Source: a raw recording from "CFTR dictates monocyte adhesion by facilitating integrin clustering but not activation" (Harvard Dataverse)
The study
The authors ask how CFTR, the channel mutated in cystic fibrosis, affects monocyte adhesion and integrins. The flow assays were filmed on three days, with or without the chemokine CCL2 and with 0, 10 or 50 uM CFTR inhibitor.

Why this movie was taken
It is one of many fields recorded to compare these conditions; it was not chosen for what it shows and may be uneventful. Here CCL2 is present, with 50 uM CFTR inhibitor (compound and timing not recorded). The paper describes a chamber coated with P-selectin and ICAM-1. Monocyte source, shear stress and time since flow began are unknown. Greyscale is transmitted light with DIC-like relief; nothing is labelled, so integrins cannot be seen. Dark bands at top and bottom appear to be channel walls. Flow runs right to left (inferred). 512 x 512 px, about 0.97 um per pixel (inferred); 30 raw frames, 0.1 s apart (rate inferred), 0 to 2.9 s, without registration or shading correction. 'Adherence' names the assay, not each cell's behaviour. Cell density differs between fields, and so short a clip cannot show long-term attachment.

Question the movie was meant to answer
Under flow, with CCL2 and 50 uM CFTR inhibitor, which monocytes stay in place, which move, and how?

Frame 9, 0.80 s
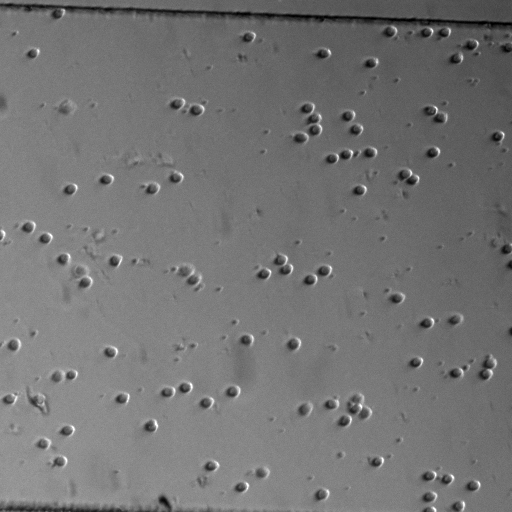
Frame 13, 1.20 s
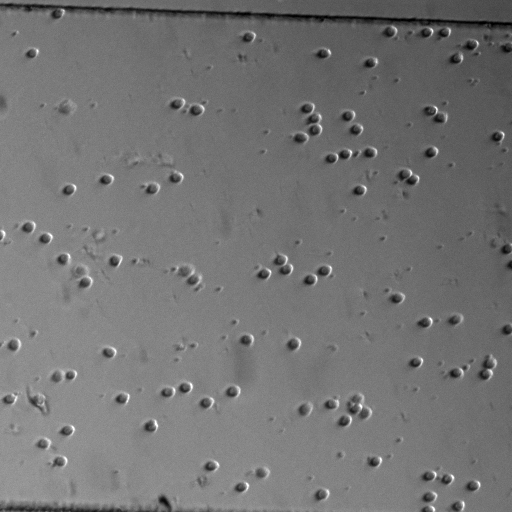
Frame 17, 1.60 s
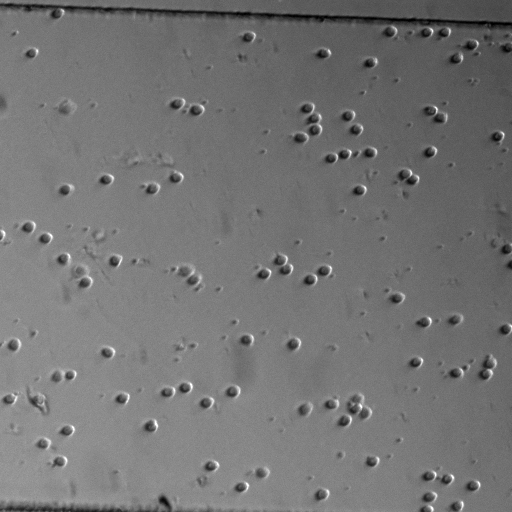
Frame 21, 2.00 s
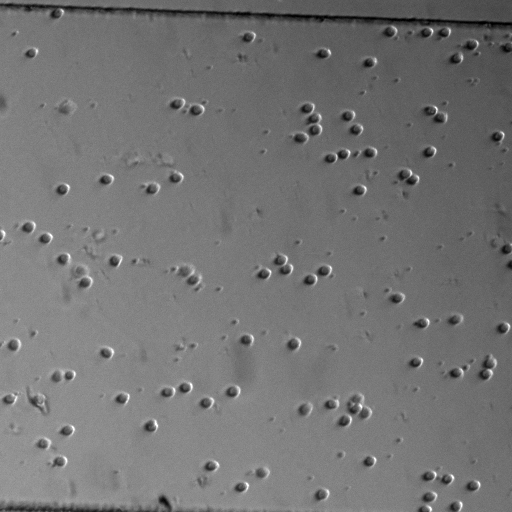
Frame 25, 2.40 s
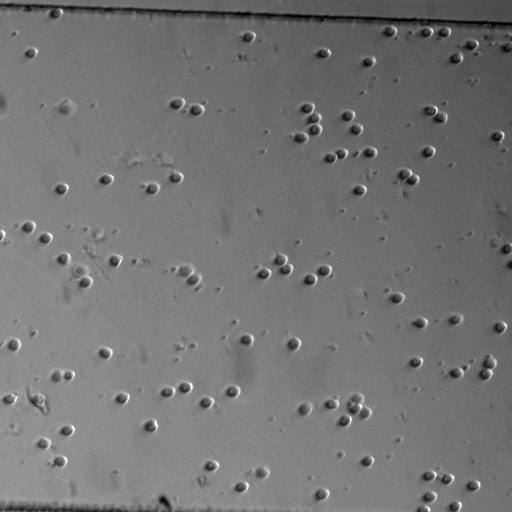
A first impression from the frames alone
The lost monocyte detaches just as its leading bump turns underneath it. Seen: after the slip at 0.60 s the cell carries a small bump on its leading side. The bump shrinks during the quicker creep from 2.40 to 2.60 s, when the cell also seems to shift sideways by a micrometre or two. By 2.70 s the cell is gone. Inference: a round cell about 12 um across that rolls without sliding turns by distance divided by radius. The roughly 8-9 um crept while the bump was visible is therefore about a quarter turn or a little more, enough to bring a bump from the leading side to the contact zone. A bleb or attached particle poor in PSGL-1 would then hold the bonded face off the coating and could trigger release. This gives a mechanical cause for the loss that needs neither CFTR nor integrin failure. It is a single case and the timing could be coincidence.

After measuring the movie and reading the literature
Bump on rolling monocyte dips before it detaches
One slowly rolling monocyte carried a bump that became less prominent as the cell sped up and then tore loose, but the bump was never seen to reach the surface and at least two other cells with bumps stayed attached, so what caused the release is untested.

The decisive test came out short: the bump was not seen to reach the surface before the cell let go, and bond content could not be tested. What remains is one cell, one release.

A monocyte rolling on P-selectin and ICAM-1 is held by a few bonds and tethers. A bump on its surface should come forward, down, and finally under. The first reader proposed that this broke the hold.

The sequence is real. The cell slipped 9.9 px over frames 6-8, then crept about 10 um with a bump on its downstream side. The bump was most prominent around frames 18-21 and lost about 0.6-0.7 px by frames 26-27, against 0.1 px of noise. In those last frames the cell sped up and swung 2.6 px sideways. Early in frame 28 it left: a faint ghost and a streak across two frames, about 2.4 mm/s if the rate is 10 frames/s. These are raw frames, so no projection or averaging made it.

Rotation is plausible but unproved. Length follows travel slightly better than time (R2 0.79 against 0.69), but its curvature puts the bump only about 25 degrees past the leading equator; assumed pure rolling gives 46. Among 45 other rollers measured the same way, 2 had a more concave length curve, but 6 had as large a final kind of fall, some probably segmentation errors. Only 1 of 45 swung sideways as far.

The causal step has counts against it. Of three clear bump- or lump-bearing rollers, one was lost. In field 10, same treatment, a cell slipped, showed a leading bump and stayed. In untreated field 2 a lumpy cell brought its lumps to the rear, jumped 8.2 px, and stayed. A fourth, uncertain case stayed too. The jump fits a milder idea, that bumps time slips, but six of nine large slips were in cells without an obvious bump.

My preferred reading, chance failure of a last off-centre anchor, is also inferred. Tether breakage is known to give microjumps and sideways displacement. Yet only one of nine slipping rollers was seen to detach, so a slip does not predict loss in these clips.

The nearest work opened is PMC5349612: adhesion around rolling HL-60 cells is patchy, with transient detachments. Flipping over a bound pseudopod before detachment is also known. Only a single unlabelled example is new. The source record does not discuss it; the paper could not be opened. Nothing here bears on CFTR or integrins.

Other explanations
1. Bump contact triggers release (the finding), about 10%. Count: 1 release among 3 clear bump- or lump-bearing rollers (4 with the uncertain one). For: under assumed pure rolling the bump is at 46 degrees at f27, and a tip about 8 px from the centre of a 6 px cell would meet the floor at about 49 degrees (inference). In NA field 2 a lumpy leading face shrinks and the cell jumps 8.2 px over f20-22, lumps then at the rear. Against: that cell stayed; field 10 (343,505) stayed, though its bump may not have gone under; CCL2 field 4 (143,242) lost its small leading feature without release. The measured curvature gives only about 25 degrees. The other large slips (6 of 9) were in cells without an obvious bump.

2. A weakly adhesive angular patch reached the wall, unrelated to the bump, about 20%. For: patchy adhesion in PMC5349612. Against: one pass, so periodicity is untestable here.

3. Retraction, yaw or lift rather than rolling shortened the bump, about 35% as the account of the shortening (overlaps the causes above). For: inferred turn is slower than pure rolling; sideways swing coincides. Against: length follows travel slightly better than time (R2 0.79 against 0.69; weak).

4. CFTR or integrin failure: cannot be judged from one unlabelled event; it shares the remaining 13% or so with unlisted causes.

5. Imaging artefact, under 2%: ghost and streak show departure.

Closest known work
Nearest: PMC5349612 (opened). HL-60 cells rolling on P-selectin, orientation tracked: adhesion is patchy around the rolling circumference (patch about 1/4 of it), with transient detachments. Same: cell orientation governs adhesion. Differs: no visible bump, many turns. Left as new: only one unlabelled example of a visible bump losing prominence before permanent release, with no tested cause.

- PMC4474963 (opened): simulated and in vivo neutrophils with pseudopods; the body flips over the bound pseudopod, then may detach. Same: a protrusion turning in flow, and release. Differs: the pseudopod is adhesive and long (1.9 radii).
- PMC4928115 (opened): tether breakage gives microjumps and sideways displacement; about 15% of breakages put a sling in front within 100 ms. Same: slip, sideways swing. Differs: tethers were resolved by fluorescence in side view.
- PMC13685610 (opened): the group's sequel on integrin clustering; no such event in the passages read.
- PMC3656870 (monocyte tethers on VCAM-1): seen in search only.

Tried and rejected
Tests the claim needs:
- Bump angle against travel: run; does not reach contact.
- Same measure in other rollers: run; the concave pattern is uncommon (2 of 45 more concave) but the final fall is not (6 of 45).
- Do slips or bumps predict loss: run as counts; 1 of 9 slipping rollers and 1 of 3 clear bump-bearing rollers released. Too few for a rate.
- Bond content of the bump, footprint, side view of contact: cannot be run on this dataset.

Also:
- Morphological opening for the body failed in many frames; crescent-to-tip length was used instead.
- The loss detector flagged this cell and NA field 2 (148,495); the latter was a jump. It finds the known case but could miss a loss beside a neighbour; field 1 (178,285) was checked by eye and is still there.
- About 119 roller tracks, 3,397 cell-frames, one release detected. Tracks may include fragments of one cell.
- A slip leading to a front bump, from an upstream structure: 2 of 9 slips (this cell and field 10), so not a rule.
- Bump-bearing cells were picked by eye, not blind; NA field 2 strips covered only travel above 15 px.
- The 10 uM movie and NA field 7 were not opened.

